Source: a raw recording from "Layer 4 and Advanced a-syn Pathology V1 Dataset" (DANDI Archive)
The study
Alpha-synuclein preformed fibrils, which seed Lewy-like aggregates, were injected into mouse primary visual cortex (V1), and neuronal calcium was imaged there in vivo months later. One of many recordings, collected to follow layer 4 activity at 3-6 months and activity at an advanced stage of pathology in another mouse line.

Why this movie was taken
A visual stimulation run (labelled DG, read as drifting gratings) in live Scnn1a-Cre:GCaMP8s mouse 1965, 4 months after injection; whether it received fibrils or was a control is not stated. Stimulus times are not stored. Two-photon imaging of GCaMP8s, targeted mainly to layer 4 excitatory neurons; it brightens when they fire and does not label aggregates. Left: fluorescence, fixed contrast. Right: same field, dF/F above each pixel's 30th percentile in this clip, black 0% to white +79%; fine speckle is noise, embossed edges are tissue motion. 150 frames, 0.4 s apart, each averaging 4 raw frames (10 Hz), 0-59.6 s of clip time; excerpt of raw frames 435-1034 of 1500. Downsized, smoothed, rigidly aligned (largest shift 1 px); bleaching not corrected. Scale not recorded; picture may be rotated or mirrored.

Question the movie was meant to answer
Do labelled V1 neurons change in calcium signal during the visual stimulation run, and if so where, when and how much?

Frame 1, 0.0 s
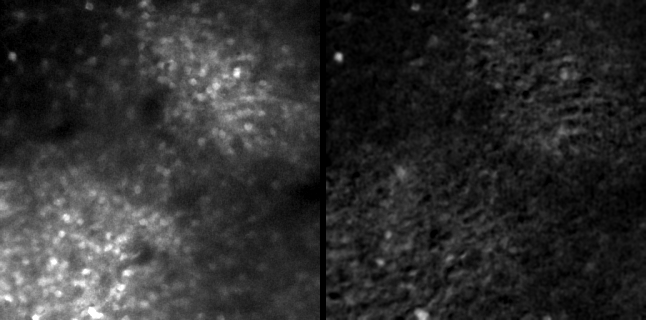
Layer 4 excitatory neurons of mouse visual cortex, the main cortical targets of visual thalamic input, are being watched through GCaMP8s. In V1 generally, thalamic drive and recurrent excitation make these cells spike, calcium enters through voltage-gated channels, and the sensor brightens quickly and fades over a few hundred milliseconds or more as calcium is cleared; local inhibition keeps firing sparse. Gratings should recruit cells whose receptive field and tuning match. Alpha-synuclein aggregates could disturb this by impairing synapses or excitability, but this animal's treatment is not stated and aggregates are unlabelled.

Labelled somata and neuropil crowd into two dense patches separated by dimmer tissue with scattered cells. The patchiness may reflect uneven expression, or a curved layer cut by a flat imaging plane; the darkest gaps are probably blood vessels or their shadows.

The population is not far above its baseline now. Many patch cells have high resting fluorescence yet little dF/F, so brightness alone does not mean firing. Clear calcium elevation is confined to a few somata, notably an isolated cell in the sparse tissue and one at the outer edge of the larger patch. A weak, diffuse elevation of about 10-12% covers both patches and could be neuropil activity, though its striped texture shows that tissue motion contributes. Whether a grating is showing is unknown.

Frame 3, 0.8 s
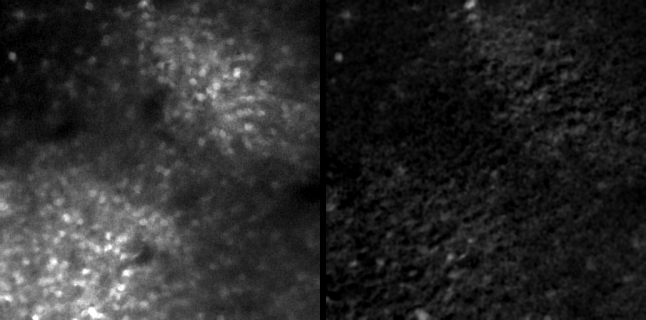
The few active layer 4 neurons are falling quiet one by one while a different cell becomes active, so firing is sparse and not synchronised. The isolated neuron in the sparse tissue still held high calcium at 0.4 s but had lost about half of its dF/F by 0.8 s. This drop probably means its spiking slowed and pumps and exchangers are now clearing calcium, letting GCaMP8s dim. A more diffuse spot at the upper margin of the larger patch follows the same course, and two small somata inside that patch fade over both intervals.

Meanwhile a cell at the tip of the smaller patch holds steady to 0.4 s and then brightens by 0.8 s, consistent with new or continuing spikes. The weak haze declines over both patches, perhaps as shared neuropil input subsides, though slight tissue movement could contribute. No patch-wide response appears, so nothing here marks a grating onset; spontaneous firing would look the same.

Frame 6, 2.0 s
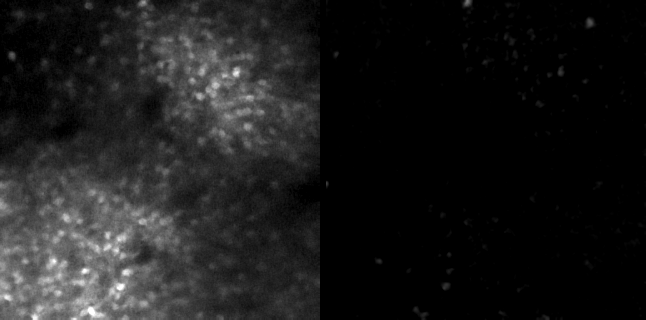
A new handful of layer 4 neurons becomes active while earlier ones fade, so activity remains sparse and staggered. A cell in the dim tissue beyond the smaller patch begins to brighten at 1.2 s and is slightly stronger at 1.6 s. Two somata inside that patch stand out at 1.6 s. These rises probably reflect separate spike bursts. The isolated neuron brightens again at 1.2 s, consistent with renewed firing, then fades, while the smaller patch's tip cell peaks at 1.2 s, stays elevated at 1.6 s and then dims.

Between 1.6 and 2.0 s the weak haze vanishes everywhere, even in sparsely labelled tissue. The fall is only about a tenth of the resting signal, and jGCaMP8s can drop this quickly once firing stops, with a half-decay near 200 ms in mouse brain [PMC10060165], so a shared loss of neuropil calcium is plausible; a small brightness change is the alternative. Dimming of single cells at 2.0 s partly rides on this shared fall. A soma in the larger patch stands out at 2.0 s only because its surroundings have dimmed, since its own fluorescence hardly changes. No stimulus onset can be assigned.

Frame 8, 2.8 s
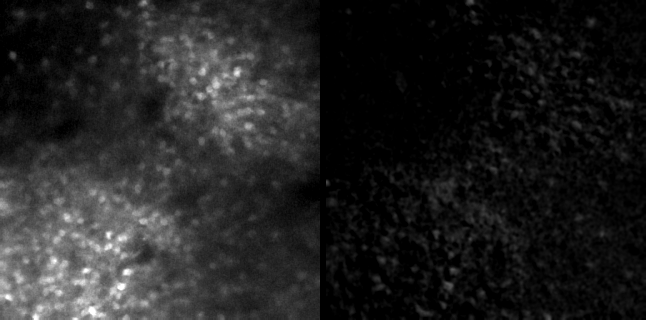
Layer 4 may be entering a weak, shared rise in neuropil calcium, with no strong recruitment of individual neurons. Low dF/F returns first within the two patches at 2.4 s, then by 2.8 s reaches the dim tissue between and beside them, while the sparsely labelled region around the isolated neuron stays near baseline. A simple gain change should raise dF/F there too, so it explains this rise poorly. The smoothest elevation, along the larger patch's inner margin, is the best candidate for summed dendritic and axonal activity, perhaps from thalamic or recurrent drive. Elsewhere the embossed texture points to tissue movement, possibly including a focus shift, which could account for much of it.

Single cells stay staggered: the cell beyond the smaller patch fades steadily, probably clearing calcium after its burst, while a soma deep in the larger patch remains elevated through 2.8 s. A grating response is possible but cannot be separated from spontaneous or arousal-linked activity.

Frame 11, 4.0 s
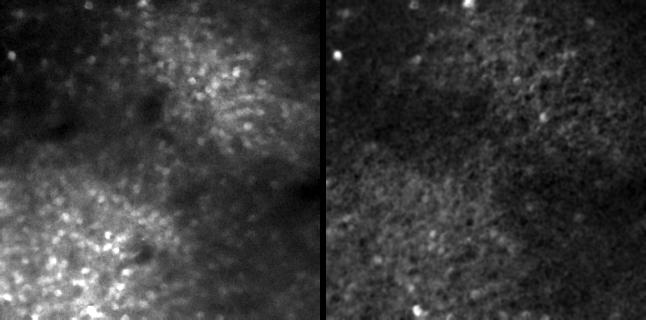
Layer 4 now looks more engaged, with a shared calcium rise building as several neurons fire strongly on top of it. The diffuse elevation grows over 1.2 s, first favouring the larger patch's inner margin, then filling most of that patch by 4.0 s. Its texture is also less embossed, so tissue movement explains it less well than before; summed dendritic and axonal calcium is the better reading. The dim tissue beside the larger patch lags, but some sparse tissue now rises too, so a shared brightness change may still contribute.

The isolated neuron and the smaller patch's tip cell climb stepwise from 3.2 s to strong peaks, probably as repeated spikes add calcium faster than it is cleared. A cell at the larger patch's outer edge jumps mainly by 4.0 s, while a soma deeper inside peaks at 3.6 s and fades. This mix of near-coincident and staggered activity could be a grating response of selectively tuned cells, or an arousal-linked or spontaneous event.

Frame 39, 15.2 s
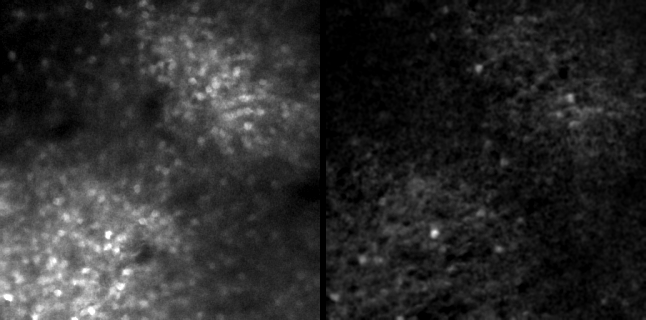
Layer 4 now gives its largest regional response so far: the smaller patch lights up as a population between about 6.4 and 9.6 s. At 6.8 s its diffuse dF/F jumps to about 32%, while the larger patch stays near 18%, and several of its somata switch on within one or two frames; its clearly active cells go from about six at 6.0 s to as many as seventeen at 7.2 s. More cells join at 7.2 and 8.4 s, including one near the patch's far side and one in the sparse tissue. A brightness or focus change would have lifted both patches alike, so shared synaptic drive to one part of layer 4 is the better reading. A grating suiting those cells could supply it, as could a spontaneous event.

Activity then passes largely to the larger patch. Its brightest soma, raised on and off since 3.6 s, peaks at 10.0 s and again near 13.2 s, its neighbour near 12.8 s, and two smaller-patch cells join abruptly at 11.6 s. The pair fades over 2-3 s, much slower than the sensor's half-decay of about 200 ms [PMC10060165], so spiking probably tapers rather than stops. The isolated neuron, tip cell and edge cell, all strong at 4.0 s, are near baseline by 15.2 s.

The haze falls away at 10.0 and 13.2 s and returns at 15.2 s, strongest in the patches. Active somata still stand out clearly against the dark surround at 13.2 s, so a loss of shared neuropil calcium explains most of these falls better than dimmer illumination would.

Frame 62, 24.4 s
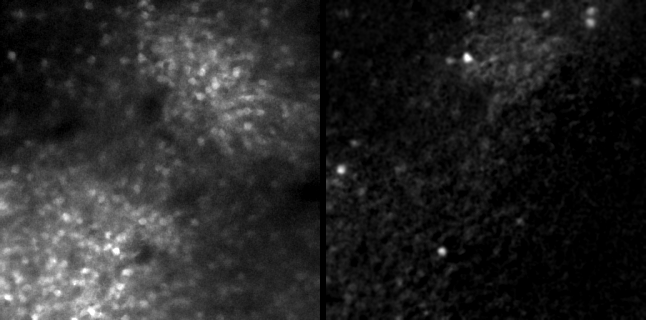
Layer 4 passes through a broad larger-patch response, a short run of single-cell bursts and a quiet spell before a new set of neurons fires. At 16.0-16.4 s diffuse dF/F reaches about 25% in the larger patch and 17% in the smaller one, and about fifteen larger-patch somata are elevated together, including one near its inner margin that jumps within a frame. This points to shared input weighted toward that patch. The haze then collapses by 16.8 s. Two somata on the larger patch's outer side jump at 18.0 s and a smaller-patch soma at 19.2 s, each with little accompanying haze, so these look like individual bursts.

The larger patch's bright soma is back at baseline by 20.4 s and few cells are more than weakly raised until about 22 s. At 22.4 s three scattered cells brighten, two in or bordering the larger patch and one in the dim tissue beside it. At 23.6 s a stronger group emerges across both patches, suggesting shared input to selected cells. The larger patch's outer-margin neuron is already fading slightly at 24.4 s, while a deeper soma and the smaller patch's edge cell are still climbing, consistent with continuing spikes. The deep soma lies beside the one active from 8 to 16 s but was only weakly raised then, as expected in mouse V1, where nearby cells differ widely in tuning despite weak local clustering [PMC4974656].

Diffuse signal at 24.4 s favours part of the smaller patch, which suggests local neuropil activity. The clearest haze peaks so far, near 4.4, 7-8.4, 12.4, 16 and 23.6 s, fall roughly at multiples of 4 s, a hint of paced drive.

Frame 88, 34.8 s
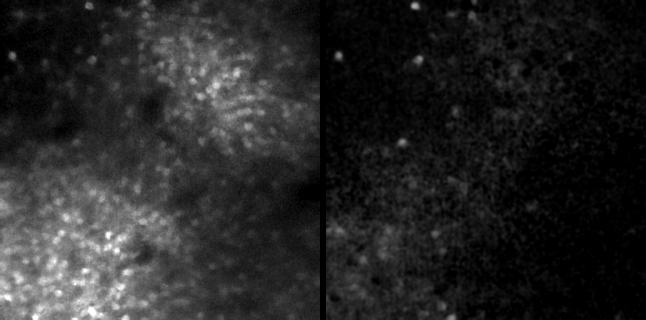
Layer 4 goes through two closely spaced bouts of selective firing, with the sparsely labelled tissue now contributing as much as the dense patches, and most of these cells are recovering at the end. A larger-patch neuron at the field edge switches on at 25.2 s and stays near the top of the display range until about 31 s. A sensor that halves in about 200 ms [PMC10060165] would not hold this, so the cell probably keeps spiking for some six seconds.

At 27.2-28.4 s diffuse dF/F returns over the whole field and many scattered cells rise with it, including one in the dim tissue beside the larger patch that stays raised to about 32 s. Two adjacent somata deep in the larger patch, the one bright at 24.4 s and its neighbour active at 8-16 s, are elevated together at 28.0-28.8 s and again at 30.8-32.0 s, so this pair can be co-active, perhaps through shared input. The isolated neuron is strong from 30.0 to about 33 s, and another cell in that sparse tissue becomes bright at 31.2-31.6 s; both then dim over a second or two as spiking tapers. A different larger-patch soma jumps at 32.4 s, and one at that patch's margin strengthens to 34.0 s even as the background falls, so its rise is probably real.

The haze falls away between 32.4 and 33.2 s and returns at 34.8 s. Its peaks at 27.6-28.4 and 31.2-32.4 s continue the roughly 4 s spacing, which favours paced neuropil activity over random brightness changes, although no single grating onset can be assigned.

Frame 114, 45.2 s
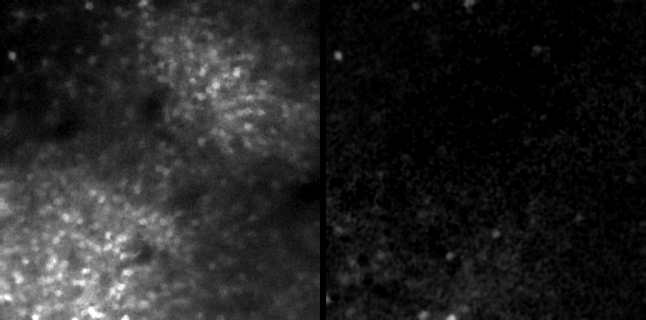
Layer 4 gives another broad response early in this interval and then settles toward baseline through weaker bouts. At 35.2 s diffuse dF/F jumps to about 20-23% in both patches and some fourteen cells rise at once, suggesting shared input. An inner larger-patch soma switches on then and is still raised at 45.2 s, a ten-second elevation that implies continued or repeated spiking. Two more larger-patch somata become strong at 36.0 s and fade over about 2-4 s, several smaller-patch cells are active at 35.6-36.8 s, and a neuron in the sparse tissue at the field edge jumps at 37.2 s.

Timing then spreads out. At 40.0-40.4 s diffuse signal rises in the larger patch to about 14% while the smaller patch stays near 1%, so this is a regional event. The isolated neuron near the field edge fires in bouts at 40.0-41.2 s and again at 43.2-44.0 s before dimming. One soma at the larger patch's inner margin strengthens at 41.6 s as the background falls and is weak by 42.0-42.4 s, suggesting a brief burst. A cell toward the patch's inner border peaks near 43.6 s and fades.

At 42.0-42.4 s dF/F almost vanishes. The neuropil falls some 15% below its usual low, but the excess of bright somata over their surroundings drops only a few percent. Dimmer illumination would cut both equally, so collective quieting of neuropil explains most of this trough. The haze is back at 43.2-44.0 s.

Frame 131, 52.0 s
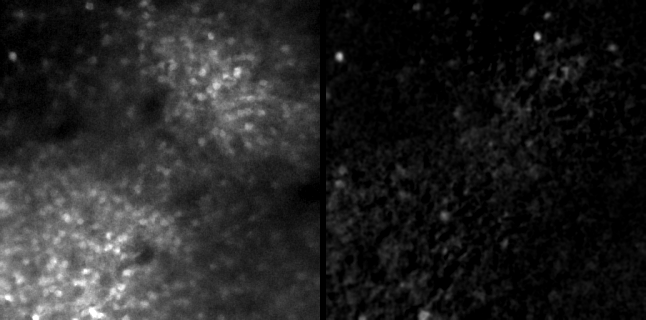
Layer 4 runs through another staggered bout, and most of these neurons are fading by the end without falling fully silent. At 45.6 s an outer larger-patch cell bursts briefly while diffuse signal favours the larger patch. At 46.4 s the smaller patch's outer-margin neuron goes from baseline to near the display limit in one frame, before any haze builds, and it stays elevated to 52.0 s with small renewed rises near 50 and 51.6 s. That is many times the sensor's decay time, so it probably keeps spiking for over five seconds.

Shared signal builds at 47.6-48.0 s across both patches and the tissue between them, joined by a soma at the larger patch's inner tip and a cell in the dim tissue beside it, which is nearly gone by 49.6 s. Two adjacent somata near the larger patch's inner margin become active in sequence: one stands out by 48.4 s, its neighbour by 48.8 s. The first fades by 51.2 s while the second persists, so shared input may recruit them but their firing is not locked.

The isolated cell in the sparse tissue jumps between 49.6 and 50.0 s and stays bright at 50.4 s after the haze vanishes, supporting a real burst. The haze's reversals within 0.4 s are within reach of a sensor with a 200 ms half-decay [PMC10060165], so speed alone does not make them brightness changes. The 48 s peak again sits on the roughly 4 s spacing, but no single grating onset can be assigned.

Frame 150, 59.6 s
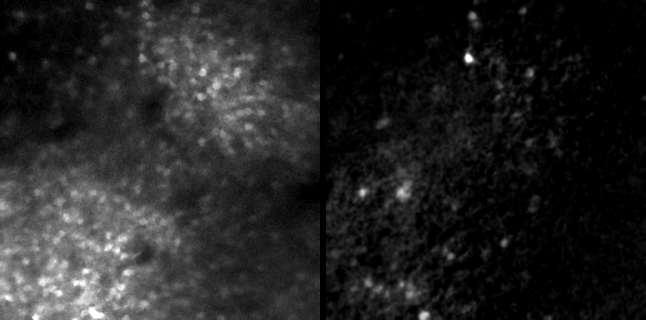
Layer 4 hands its activity from one small set of neurons to another as the clip ends. After a quiet stretch broken mainly by one outer larger-patch cell bursting at 53.6 s, the isolated neuron and a soma deep in the larger patch are strong by 55.2-55.6 s. A cell at the patch's inner margin jumps at 56.0 s and a soma across the neighbouring dark gap, probably a vessel, strengthens to 56.8 s, while diffuse signal peaks at 56.0-56.4 s. The gap-side soma weakens from 57.2 s; the other three hold until about 57.6 s and then weaken. The first two are nearly back to baseline by 59.2 s, and the gap-flanking pair stays at about half its peak even as the background recovers, so tapering spikes explain the decline better than the shared dip at 58.0 s, in which the excess of bright somata over their surroundings hardly changes.

At 59.2-59.6 s a cell on the smaller patch's edge and two spots in the larger patch rise together, suggesting shared input to selected cells. One spot is diffuse and was weakly raised at 56.0 s, so it may be an out-of-focus soma or local neuropil, reactivated. Across the clip, individual neurons clearly change, and the broad rises recur about every 4 s, as repeated stimulation could produce, but without stimulus times no bout can be assigned to a particular grating.

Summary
Layer 4 excitatory neurons receive thalamic and recurrent input. Their spikes admit calcium, and GCaMP8s brightens, then dims as calcium is cleared. In this clip, activity passes between small, changing sets of cells across two densely labelled patches and the sparser tissue around them, on top of broad rises that recur about every 4 s. Several cells fire strongly near 4 s. The strongest regional response follows at 6.4-9.6 s, when the smaller patch's diffuse signal reaches about 32% against 18% in the larger patch and up to seventeen of its somata are active together. Broad rises near 12 and 16 s favour the larger patch, whose best-sampled soma has repeated calcium rises at about 4-5, 7.5 and 9-17 s, followed by a dim tail to about 20 s. A new set appears at 22-24 s. That same soma returns near 28 and 31 s, together with its neighbour, then stays close to baseline after about 36 s. A broad response recruits both patches at 35-37 s, and other cells carry bouts near 43-45, 46-52, 55-58 and 59.6 s. Some cells stay elevated for 5-10 s, far longer than the sensor's half-decay of about 200 ms [PMC10060165], so they probably keep spiking. Neighbours are sometimes co-active and sometimes sequential.

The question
Partly answered. Individual neurons clearly change: scattered somata in both patches and sparse tissue rise over 0.4 s to about 1 s and fade over one to several seconds. The strongest exceed the display limit of +79% dF/F. Diffuse signal rises by up to 20-30% and falls again within one or two frames. It often differs between the patches, and bright somata lose less of their excess than the neuropil around them, so a brightness change alone does not explain it; neuropil calcium probably makes up much of it, with tissue motion adding texture. The 4 s rhythm is what repeated stimuli would produce, and in other work V1 neuropil responds to gratings more reliably than nearby somata [PMC5519560]. Without stimulus times, however, the movie cannot tie any single response to a grating or show tuning, and it cannot reveal an alpha-synuclein effect, because treatment is unstated and there is no matched comparison.

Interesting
1. The broad rises repeat at 4.0 s (peaks near 4, 8, 12, 16, 24, 28, 32, 35-36, 44, 48 and 56 s, with some cycles weak), and single-cell onsets cluster at the same phase. Two other visual runs of this mouse show the same period, the one from the same month at the same phase of the run to within 0.1 s. Two other mice show it more weakly, and a spontaneous run from a further mouse does not. Stimulus pacing is therefore likely. Uniform screen light is unlikely, since in most rises the added signal scales with labelling. Paced arousal or small movements remain possible. Test: recover the stimulus log and sort responses by direction.

2. The repeatedly active larger-patch soma drops out after about 36 s. The silence is fairly certain; the cause is not. Stimulus preference, adaptation, arousal or a small focus shift could explain it. Test: repeated gratings with running, pupil and focus tracking.

3. About half of the brightest resting somata show little local dF/F. They may express more sensor, hold high calcium, or fire tonically, which a percentile baseline would hide. Dimmer patch somata are quiet even more often, so sparse firing alone may be enough. Test: check nuclear filling, image an activity-independent reference, record targeted cells electrically, and stain for phosphorylated alpha-synuclein.

